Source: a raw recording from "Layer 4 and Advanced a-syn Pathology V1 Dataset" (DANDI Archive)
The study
Alpha-synuclein preformed fibrils, which seed Lewy-like aggregates, were injected into mouse primary visual cortex (V1), and neuronal calcium was imaged there in vivo: in layer 4 at 3-6 months, and at an advanced stage (11-13 months) in Thy1-jRGECO1a mice.

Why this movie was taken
It is one of many recordings made to follow cortical activity, here a spontaneous run (session 11mpi-spont02) in live Thy1-jRGECO1a mouse 1214, 11 months after injection. Whether it received fibrils or was a control is not stated. jRGECO1a is a red calcium indicator in excitatory neurons; it brightens when they fire and does not label aggregates. Two-photon, one plane, 10 frames/s. Left: fluorescence, fixed contrast. Right: same field, rise above each pixel's 30th percentile in this clip, 0% (black) to +74% (white); fine speckle is noise, embossed edges are tissue motion, and steady signal or decreases do not show. The 59.6 s excerpt (raw frames 2309-2908 of 3000) has 150 frames, 0.4 s apart, each averaging 4 raw frames, then rigidly aligned and smoothed in time and space, so brief events are blurred. Bleaching is not corrected. Scale and depth not given; orientation may be rotated or mirrored. The excerpt was not chosen for its content.

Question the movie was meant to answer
What spontaneous calcium activity, if any, occurs in this field, where and when, and is any of it shared between cells?

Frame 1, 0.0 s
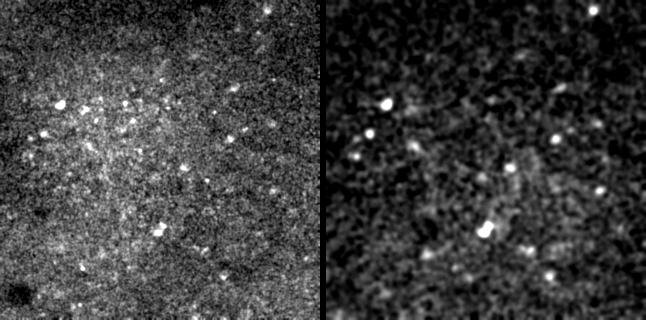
This is the primary visual cortex of a living mouse, where excitatory neurons carry jRGECO1a in cell bodies and in the dendrites and axons that form the surrounding neuropil. Spikes open voltage-gated calcium channels; calcium binds the indicator, which brightens and then fades over a few hundred milliseconds as calcium is cleared. Without an imposed stimulus, recurrent and thalamic input and changes in arousal normally drive sparse firing, sometimes shared across neuropil. Seeded alpha-synuclein can raise cortical activity (in mouse somatosensory cortex, PMC8643497), but this animal's treatment is unstated, so the excerpt can reveal activity patterns, not assign them to pathology.

At the start, the neuropil is already raised across much of the field, more in the lower half than the upper, so this frame probably catches a bout of shared synaptic and dendritic activity under way. Somewhat over a dozen compact spots stand higher still above their own baselines, among them a touching pair, which has nearly doubled in brightness. These are probably somata or thick processes loaded with calcium by spikes. Indicator trapped in lysosomes, known for jRGECO1a and unresponsive to calcium (PMC4846379), would be steadily bright and should not show as a rise. The dark patch near one corner is probably a vessel. One frame gives no timing; separate rises and decays in place would favour calcium.

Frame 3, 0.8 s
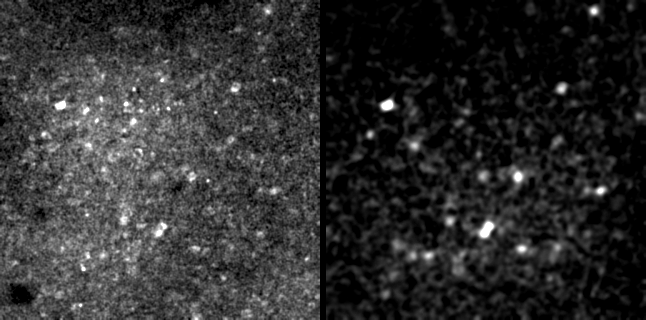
The shared activity is subsiding while single cells go on firing. Over 0.8 s the neuropil loses about half of its elevation, in both halves of the field, as expected when input to many processes wanes and calcium is cleared. The touching pair keeps almost all of its rise in place, so these two cells probably continue to spike after the population has begun to quieten.

Near the centre, one spot falls to about a third of its rise as another, roughly a soma's width away, climbs from near baseline to about double its resting brightness. Two neighbouring cells or processes firing in succession would produce that handover. Several sources in the lower half also strengthen by 0.8 s while two to the right of the touching pair fade, so turnover is not a simple dimming of everything.

A shift of the tissue is a weaker explanation: the field moves sideways by less than half a pixel, and persistent granules and vessel profiles stay put. A small depth change cannot be excluded from one plane, but it would not brighten and dim neighbours selectively.

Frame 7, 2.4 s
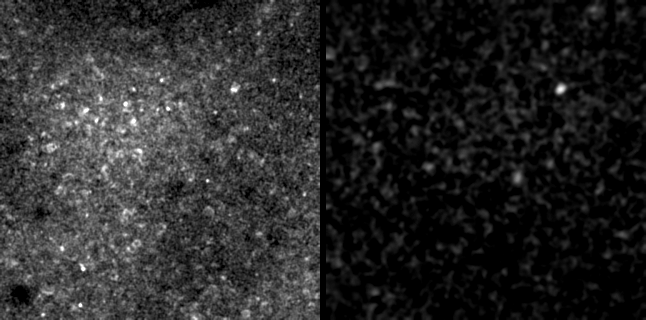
The active cells clear calcium at different rates, which points to separate firing histories rather than to one event affecting the whole plane. The touching pair falls together, to roughly half by 1.6 s and about a quarter of its rise by 2.0 s. The central source peaks at 1.2 s and is still modestly raised at 2.4 s, while a soma toward the upper right stays strongly raised throughout.

The pair was therefore active and not steadily bright, which excludes trapped indicator or lipofuscin as its main signal. Its fall takes longer than the 0.1-0.2 s half-decay reported for this indicator in anaesthetised Thy1 mice (PMC6181368), so its spikes probably tapered off instead of stopping at once, with time averaging adding some blur.

The neuropil finishes its decline by about 1.2 s and then stays low. The number of raised sources drops from about twenty to three. The ring-like somata and granules across the field keep their positions and contrast, so little of this looks like tissue leaving the plane. The persistent granules remain good candidates for trapped indicator or lipofuscin.

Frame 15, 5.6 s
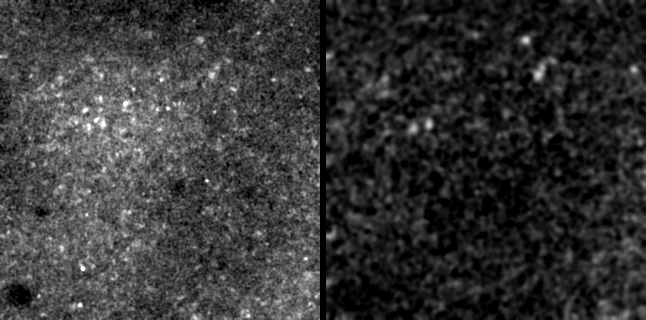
The network runs at low level, with different cells active one after another and no more than about a dozen raised at once. Right of centre, a single cell rises by about 40% at 3.2 s and fades by 4.0 s while its close neighbour stays near baseline. Two spots near the centre rise by 3.6 s and fade by 5.2 s; another pair follows on the left, one partner leading the other by about 0.4 s. Such second-long, staggered rises suit brief bursts in separate neurons.

Along an oblique line in the upper field, probably a dendrite or a row of processes, one segment is strongest near 4.0-4.4 s and gone by 5.2 s, while the next brightens to a peak at 5.6 s. Separate activity in two branches or two cells could produce this.

The neuropil is not silent: after its fall it regains a weak elevation by about 3 s and starts to climb at 5.6 s. The ring-like somata and granules keep their contrast in both halves of the field, and the corner vessel keeps its size, so there is no clear sign of a depth shift driving these changes.

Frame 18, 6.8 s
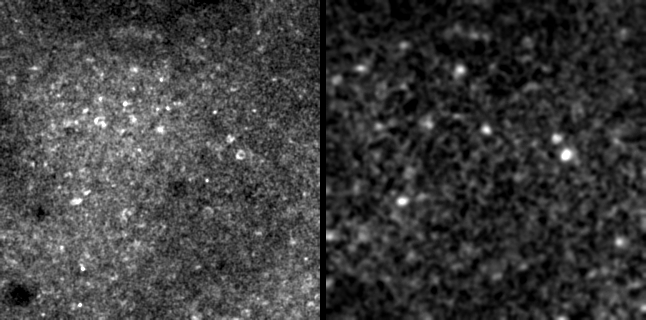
Many cells and the surrounding neuropil now become active together. The neuropil rises across the field, most in the lower half at first, and the number of raised sources grows from about a dozen to nearly twenty by 6.8 s. Shared synaptic input or a change in arousal would recruit dendrites, axons and some somata in this way.

Two neighbouring cells right of centre give the clearest somatic firing so far. They are at most weakly raised at 6.4 s and up by some 60-75% at 6.8 s, the larger as a small ring, which fits indicator in cytoplasm around a dark nucleus. The larger slightly leads; it is the cell that fired without its neighbour at 3.2 s.

Other cells keep their own timing. The upper-field process fades by 6.4 s. In the pair on the left, the leading member is down to baseline while the other stays raised through 6.8 s. An elongated source in the lower left climbs steeply by 6.4 s and holds. The tissue outlines change little, so entry of cells into the plane is not needed to explain these rises.

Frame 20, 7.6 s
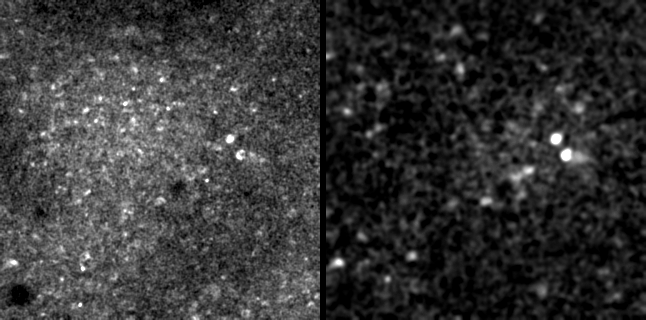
The two neighbouring cells right of centre fire together at the height of a field-wide rise. The larger led at 6.8 s; its partner catches up by 7.2 s, and both reach about twice their resting brightness and hold it at 7.6 s. In the raw fluorescence they outshine nearly every other soma. The larger keeps its broken ring, while a faint streak strengthens on its side away from the partner, possibly a proximal dendrite or active neuropil. Overlapping bursts driven by shared input explain this well, although direct coupling between the two is not shown.

The neuropil peaks across the whole field at 7.2 s and has begun to fall at 7.6 s. About two dozen sources are raised at the peak, more than independently timed transients would usually reach, which supports a population event rather than coincidence.

The event is not uniform: the lower-left source has nearly gone by 7.6 s, while elongated sources near the centre, beside a dark, probably vascular profile, are only now reaching their peak. That spread of about a second suits cells receiving the shared drive but differing in when they reach threshold and stop.

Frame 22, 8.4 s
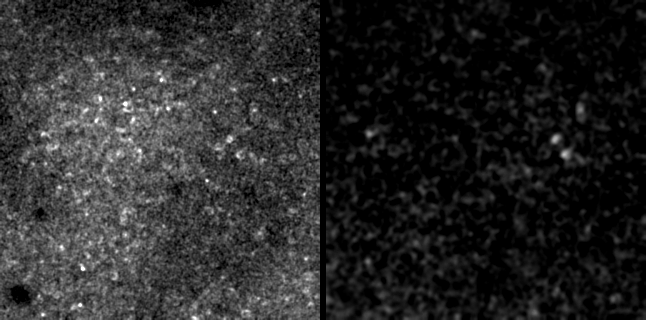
The population event ends and its cells clear calcium. The two neighbouring cells stay near their peak at 8.0 s and drop to about half by 8.4 s, so their strong activity lasted between one and two seconds. Both somata remain recognisable in the same place and shape as they dim, which fits calcium extrusion and buffering plus indicator unbinding rather than cells leaving the plane. Their parallel rise and fall remains a good example of activity shared between cells.

The neuropil falls sooner, losing about half of its elevation by 8.0 s, then levels off. The elongated sources near the centre fade to a weak residual over the same period, and the streak beside the larger cell weakens as well. The number of raised sources drops from twenty to five.

Neuropil leading the somata down is plausible biology: synaptic and fine dendritic calcium is cleared quickly from small compartments, while a soma that has fired a burst holds a larger load. The averaging in time is too coarse to measure that difference here.

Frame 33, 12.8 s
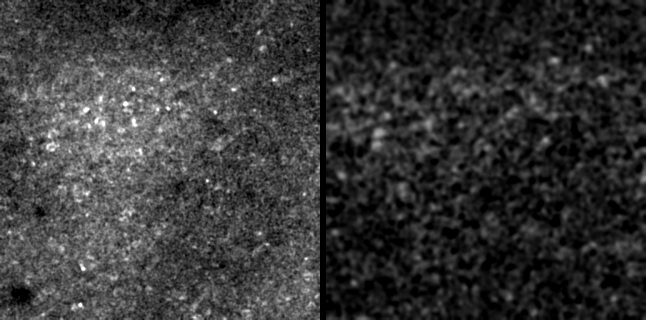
The network first becomes nearly silent, then begins another broad rise. The neuropil sinks to a floor at 10.0-11.2 s, with only about two sources raised, and by 12.8 s has climbed again across the field, most strongly in the upper half. Recurrent input or arousal could drive so broad a rise in axons and dendrites; few somata take part, about ten sources in all.

The lull shows that single cells can fire without the population. A source on the left peaks at 9.2 s and decays over two seconds, too slowly for one burst and suggesting a tapering train of spikes. The lower member of the touching pair seen in the opening second brightens again at 10.0-11.6 s, in the same place and largely without its partner. The return of the same cell is strong evidence for calcium.

On the left, a ring-like soma brightens to a peak at 12.0 s and a second ring just below it is raised at 12.8 s, as two adjacent cells active in turn. The neighbouring pair right of centre loses its elevation by about 9.6 s but leaves its raw outlines, as clearance after firing would.

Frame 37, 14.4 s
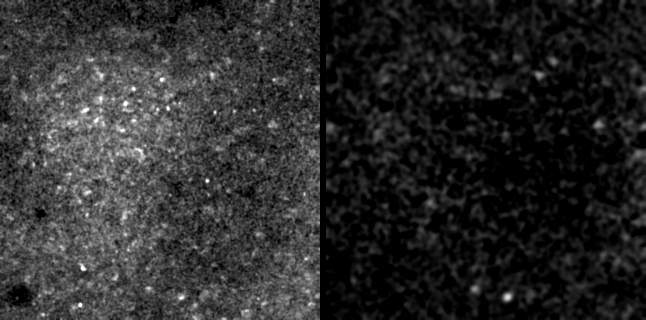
The broad neuropil rise holds for about a second and then subsides. It peaks at 13.2 s, contracts toward the upper left by 13.6 s, and has lost roughly half of its height by 14.4 s in both halves of the field. A brief bout of shared synaptic and dendritic activity followed by calcium clearance explains this course. The somata, granules and vessel profiles keep their contrast through the rise and the fall, so movement out of the plane is an unlikely cause.

Cells on the left switch off separately. Of the two adjacent spots, the lower fades by 13.6 s and the upper lasts until about 14.0 s, while a neighbour to their right is strongest around 13.2-13.6 s. Nearer the centre, a ring brightens along one side, as a soma with indicator around its nucleus would.

Near the lower edge, two compact sources strengthen from 13.6 s while the neuropil falls. The left peaks at 14.0 s, and the right is still rising at 14.4 s. They sit on somata-like outlines and run against the shared trend, so local firing explains them better than input common to the whole field.

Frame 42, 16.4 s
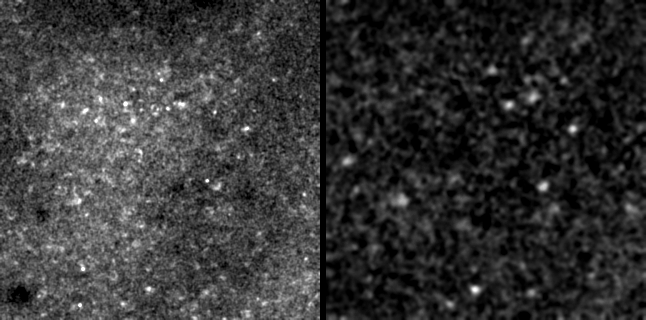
The network passes through a short dip and then recruits many cells again. The neuropil is lowest at 14.8-15.2 s and regains a clear elevation across the field by 16.4 s, when about fourteen compact sources are raised. Shared input bringing separate cells toward threshold would produce that combination.

The two sources near the lower edge fire independently. The right peaks at 14.8 s and fades through 16.0 s, with a broader neighbour raised beside it around 14.4-15.2 s. The left is back to baseline by 15.2 s, then returns more strongly at 16.4 s. The recovery of the left source in exactly the same place is what repeated bursts in one cell would give.

In the upper field, the oblique-process site that was active at 5.6 s brightens again, peaks at 15.6 s and is nearly gone by 16.4 s, a second transient in the same structure. A nearby source peaks around 16.0 s and another follows, so activity in this region passes between sites within about half a second. Whether these belong to one branching cell or to several is not resolved.

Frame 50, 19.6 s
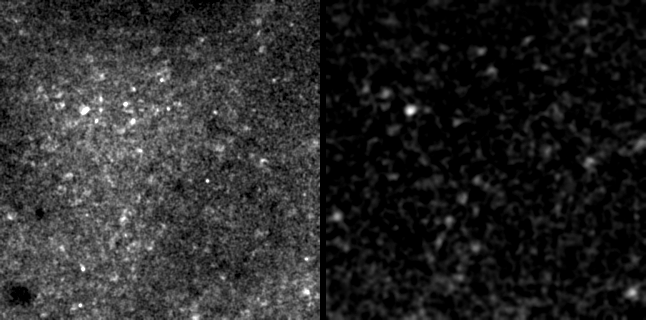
The neuropil and a changing set of cells stay active for about two seconds, the longest shared bout so far. The neuropil holds near its highest level from 16.8 to 18.4 s and then falls by about two-thirds by 19.6 s. Between fourteen and twenty sources are raised throughout, so sustained shared input, perhaps from a period of raised arousal, is the best explanation.

Membership changes during the plateau. A broad source on the left holds from 16.4 to 17.6 s and has weakened by 18.0 s, while a new set on the right and in the upper field peaks at 18.4-18.8 s. Many of the cells active near 17 s are still among those raised near 18.5 s, more than chance overlap would give, but others join or drop out.

One profile in the upper left is the strongest local calcium signal here. It is a steady spot in the raw fluorescence at first, brightens by about 60% at 18.4-19.2 s and stays raised at 19.6 s as the neuropil falls. Its outline swells with the brightening and keeps its place, as a soma beside or around a bright granule would. Sources as a group outlast the neuropil by about half a second.

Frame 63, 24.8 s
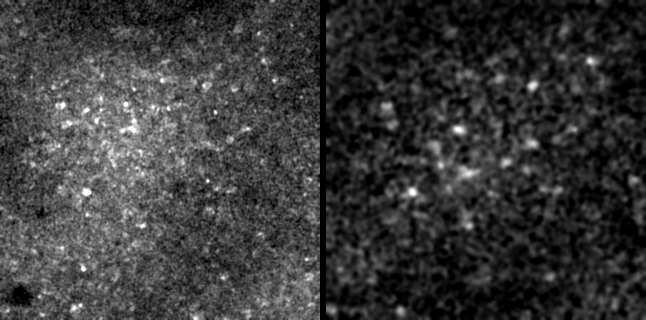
Activity is low for most of this stretch, then a shared rise begins. The neuropil stays weakly raised, reaches its lowest point at 24.0 s, and by 24.8 s has climbed across the whole field. The count of raised sources goes from one to twenty over the same 0.8 s. Recurrent input or arousal could produce so rapid a recruitment.

A smaller joint event comes first. At 21.2-22.0 s up to sixteen sources are raised with little neuropil change, including sites near the centre and the smaller cell of the neighbouring pair right of centre, this time without its partner. Seven of these sites were also raised in the opening 1.2 s, against about three expected by chance, so a similar group of cells may be firing again; a single repeat is only suggestive.

The upper-left profile decays by about 20.4 s and leaves its raw spot in place. Its left neighbour rises slowly to a peak at 21.2 s and fades by 23.2 s, which suits a run of spikes. Left of and below the centre, a soma-like spot already visible in the raw fluorescence brightens in place at 24.4-24.8 s, among the first cells to join the new rise.

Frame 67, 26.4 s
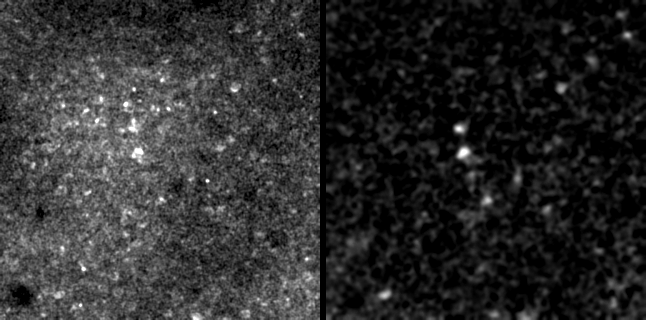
The largest population event so far sweeps the field and ends within about two seconds. The neuropil peaks at 25.2 s, strongest in the lower half, and about thirty sources are raised together at 25.2-25.6 s, clearly more than independently timed transients would reach. Strong recurrent drive or an arousal change is the likeliest cause. The persistent outlines shift sideways by no more than half a pixel, too little to light up thirty separate sites.

Cells take part in sequence. The soma-like spot left of and below the centre, among the first to rise, is back to baseline by 25.6 s. The upper of two central sources climbs by 24.8 s and stays near its peak through 26.4 s; the lobed source just below it starts only at 25.6 s and is strong from 26.0 s. One source at the upper right peaks at 25.6 s and one near the lower left at 26.0 s, each approximately doubling. The smaller cell of the neighbouring pair fires again without its partner.

In the upper right, a cup-shaped soma that had been active in the opening seconds is raised once more. By 26.4 s the neuropil has lost more than half of its elevation while the central cells still hold theirs.

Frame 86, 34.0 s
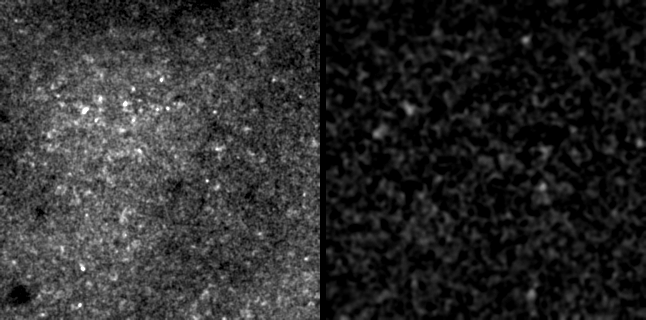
The local network falls silent after its large event and recovers only slowly. The two central sources decay together and are back to baseline by 28.4-28.8 s, leaving dim raw outlines in place, as calcium clearance would. The neuropil reaches its lowest level of the recording so far at 28.8 s, and from 29.2 to 30.0 s no source is clearly raised. Such a lull after strong firing could reflect adaptation, synaptic depression or inhibition, or simply a drop in arousal; the fluorescence cannot separate these.

One source at the left edge is active as the silence sets in, nearly doubling at 28.0-28.4 s without company, so cells can still fire on their own. The cup-shaped soma in the upper right has lost its rise but not its outline.

A faint, diffuse neuropil elevation returns by 32.4 s and holds to 34.0 s. A few sources are raised at different times, including one right of centre that peaks at 33.6 s. By 34.0 s two upper-left spots begin to rise together; one lies on the profile that was active at 18.4-19.6 s, so the same cell is probably firing again.

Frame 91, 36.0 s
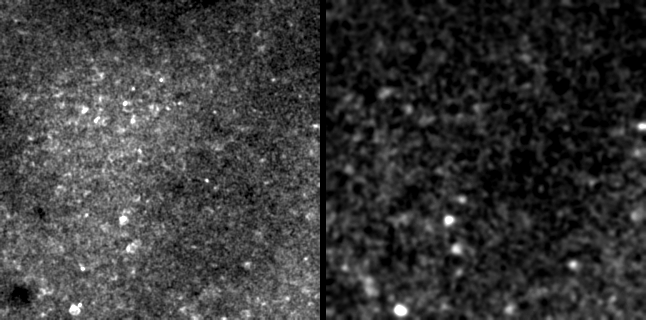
Several cells, mostly in the lower half, begin firing together as the neuropil rises around them. Two soma-like sources left of centre, one at the lower edge, one in the lower right and one at the right edge are weak or moderate at 35.6 s and strongly raised by 36.0 s, with the two edge cells leading by a fraction of a second. The lower-edge cell roughly doubles in brightness. About eighteen sources are raised at 36.0 s.

The neuropil climbs in step, from a weak elevation at 34.0 s to its local maximum at 36.0 s, higher in the lower half than the upper. That matches where most of the cells are. Input reaching the lower part of the field would raise axons and dendrites there and bring some somata to threshold.

The cells brighten on outlines already present, and persistent granules and the corner vessel keep their size, so tilting of the tissue is not needed to explain the pattern. Of the two upper-left spots, one has faded by 35.6 s, while the other, on the profile active earlier, stays raised to 36.0 s.

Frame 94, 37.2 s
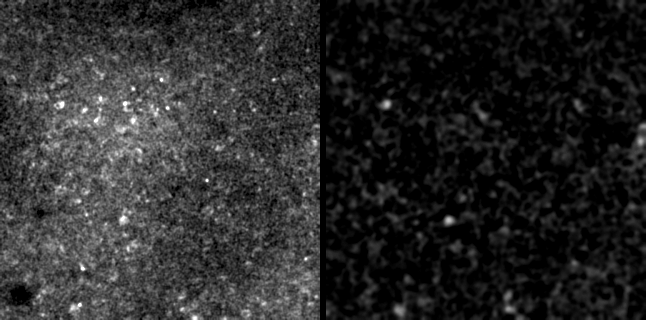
The lower-half cells finish their burst and clear calcium, each at its own pace. Four of them are near their peak at 36.4 s. The lower of the two sources left of centre then falls first, to about a quarter of its peak by 37.2 s, and the lower-right cell falls almost as fast. The lower-edge cell keeps about a third of its rise at 37.2 s. The upper source left of centre peaks latest, at 36.4-36.8 s, and still holds more than half of its rise. All remain visible as dim outlines in the same place, the test I set for calcium.

The different decays argue against a single shift of the tissue, which would dim neighbours together. They fit cells that received a common drive but fired for different lengths of time.

The neuropil drops over the same second to about half of its height, as expected if shared input ended. In the upper left another profile rises at 36.8-37.2 s as the rest decline. It is the neighbour that was active near 21 s, so this cell probably fires again, and independently of the lower group.

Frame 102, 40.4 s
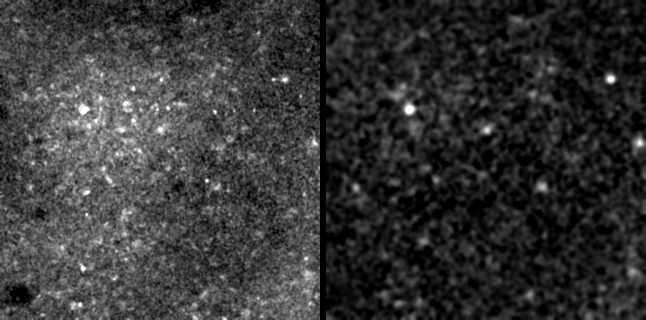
The network pauses briefly, then a new set of cells becomes active as the neuropil rises again. The upper of the two lower-half cells is nearly back to baseline by 38.0 s and leaves a dim outline, completing its clearance. The upper-left profile outlasts it and is gone by 38.4-38.8 s. The neuropil is lowest at 37.6 s and climbs to a clear elevation by 40.0-40.4 s in both halves of the field.

About a dozen sources are raised between 39.6 and 40.4 s. They overlap rather than fire strictly in turn, but their number is within what independent timing could give. A left-sided cell is strong from 39.2 to 40.0 s and fades by 40.4 s; it is the soma-like spot that was active near 24.8 s. An upper-right source peaks at 39.2 s and is gone by 40.0 s, while one at the far upper right doubles by 40.4 s.

As the left cell fades, the upper-left profile active at 18.4-19.6 s rises again by about 60%. Its return to the same rise at the same place, with its neighbours unchanged, makes calcium entry in one cell the best explanation and excludes inert lipofuscin as its main signal.

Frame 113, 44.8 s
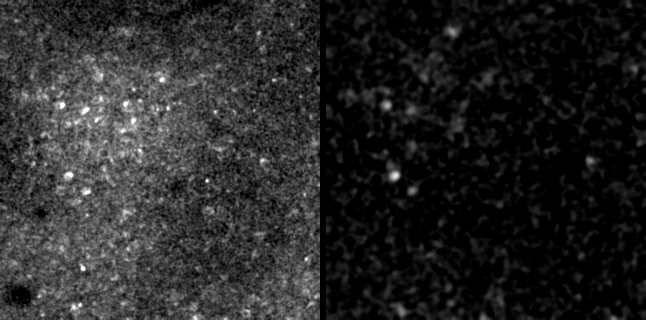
Cells first fire in a loose relay, then a joint bout recruits two strongly active cells far apart. Early on, a source right of centre peaks at 41.2-41.6 s, the far upper-right one stays high until 41.6 s, and adjacent lower-left sources are raised with different time courses. None of these coincides with a peak in the neuropil, which dips at 41.2 s.

The neuropil then climbs across the field to a peak at 43.6 s, with up to eighteen sources raised. A left-sided cell and another well across the field to its right both rise from 43.2 s, roughly double at 44.0 s, and fall by 44.8 s, the right one faster. Each is visible as a dim soma-like profile before it rises and stays in place afterwards, so both probably fired a burst under the same shared drive.

The upper-left profile adds two further transients: it decays from 40.8 s to near baseline by 42.4 s, rises again to a peak at 43.6 s, and has fallen by 44.4 s. Repeated calcium entry into one cell explains this. The neuropil collapses to about a third of its peak by 44.8 s.

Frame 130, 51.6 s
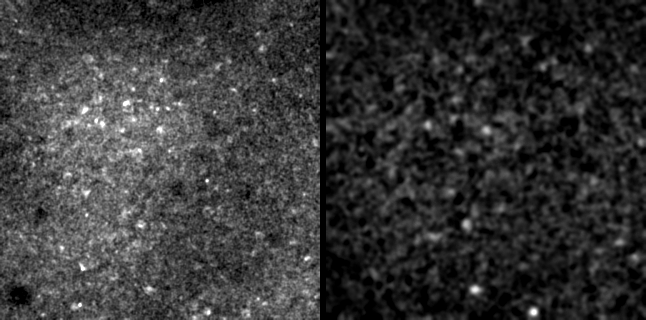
The network passes through its longest quiet spell, then a field-wide neuropil rise begins. From 45.2 to 49.2 s the neuropil stays close to its floor and only a few sources are active. A left-sided source beside the cell that fired at 44.0 s is raised from 44.8 to 46.8 s. Eight or nine scattered sources are raised around 46.4-47.2 s, including a lower-left pair; only the upper member stays strong at 48.0 s. An upper-right source stands alone at 49.2 s. Such staggered rises suggest independent firing.

By 50.4 s neuropil elevation covers the whole field evenly, with hardly any cell raised. Fixed granules and somata do not brighten in proportion, so a change in illumination is unlikely. Shared input to axons and dendrites that leaves most somata below threshold fits well; in mouse V1, neuropil fluctuations are coherent over at least 200 micrometres and much more strongly shared than those of cell bodies (PMC5519560).

After a slight dip the rise strengthens, and at 51.6 s about fourteen sources join it, two of them strong near the lower edge. One is the left lower-edge source that fired at 14.0 and 16.4 s.

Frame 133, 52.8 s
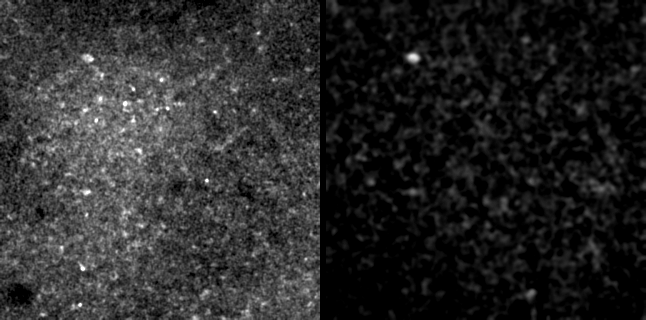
The shared bout reaches its peak and ends, while one upper-left cell keeps firing after the others have stopped. The neuropil is highest at 52.0 s with about twenty sources raised, weakens by 52.4 s and is nearly at its floor by 52.8 s, when only about three remain. The rapid joint fall is what the end of shared input would give.

The upper-left cell is a faint raw outline with little elevation at 51.6 s; it rises by about 45% at 52.0 s and nearly 70% at 52.4 s, and holds at 52.8 s against the falling neuropil. It joined late and outlasted the rest, so it probably fired a burst triggered by the shared drive and then continued on its own. Its ring fills toward a solid profile as it brightens, as a small soma would when its cytoplasm outshines the blurred nucleus.

The two lower-edge sources are past their peak at 52.0 s and largely gone by 52.4 s, alongside the central ones. At 52.0 s a thin oblique process, probably a dendrite, appears briefly left of centre, consistent with dendritic calcium during the bout.

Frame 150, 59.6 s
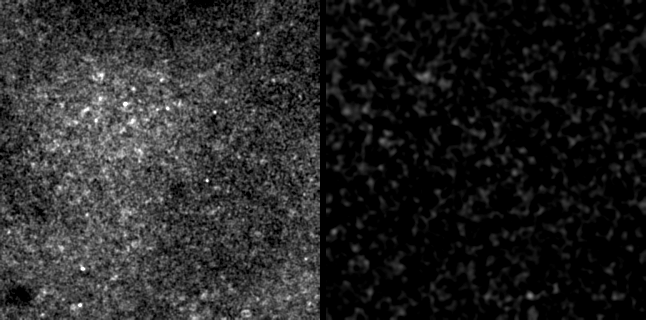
The network ends with two modest shared rises separated by quiet, and with scattered cells firing between them. The neuropil is raised at 54.4-55.2 s, and again more strongly at 58.4-58.8 s, both times somewhat higher in the lower half, and is near its floor by 59.6 s. Neither rise carries many somata, so shared input mainly to axons and dendrites explains them best.

The upper-left cell loses its elevation by 53.6-54.0 s and leaves its raw outline, completing a transient of about two seconds. A few other sources peak around 53.6 s.

Along the lower edge several compact sources are raised together at 57.2-57.6 s, while the neuropil is still low. The lower-right cell doubles at 57.6 s and still holds half of that at 58.4 s; its partners have mostly faded. This cell and one at the lower edge were both in the group active at 36.0-36.8 s. At least six sites are common to the two events, against about two expected by chance, so part of that group may have fired together again. An upper-left source peaks at 58.4-58.8 s and decays slowly, with a residual at 59.6 s. Activity shared between cells is therefore well supported over the excerpt, although what drives it is not shown.

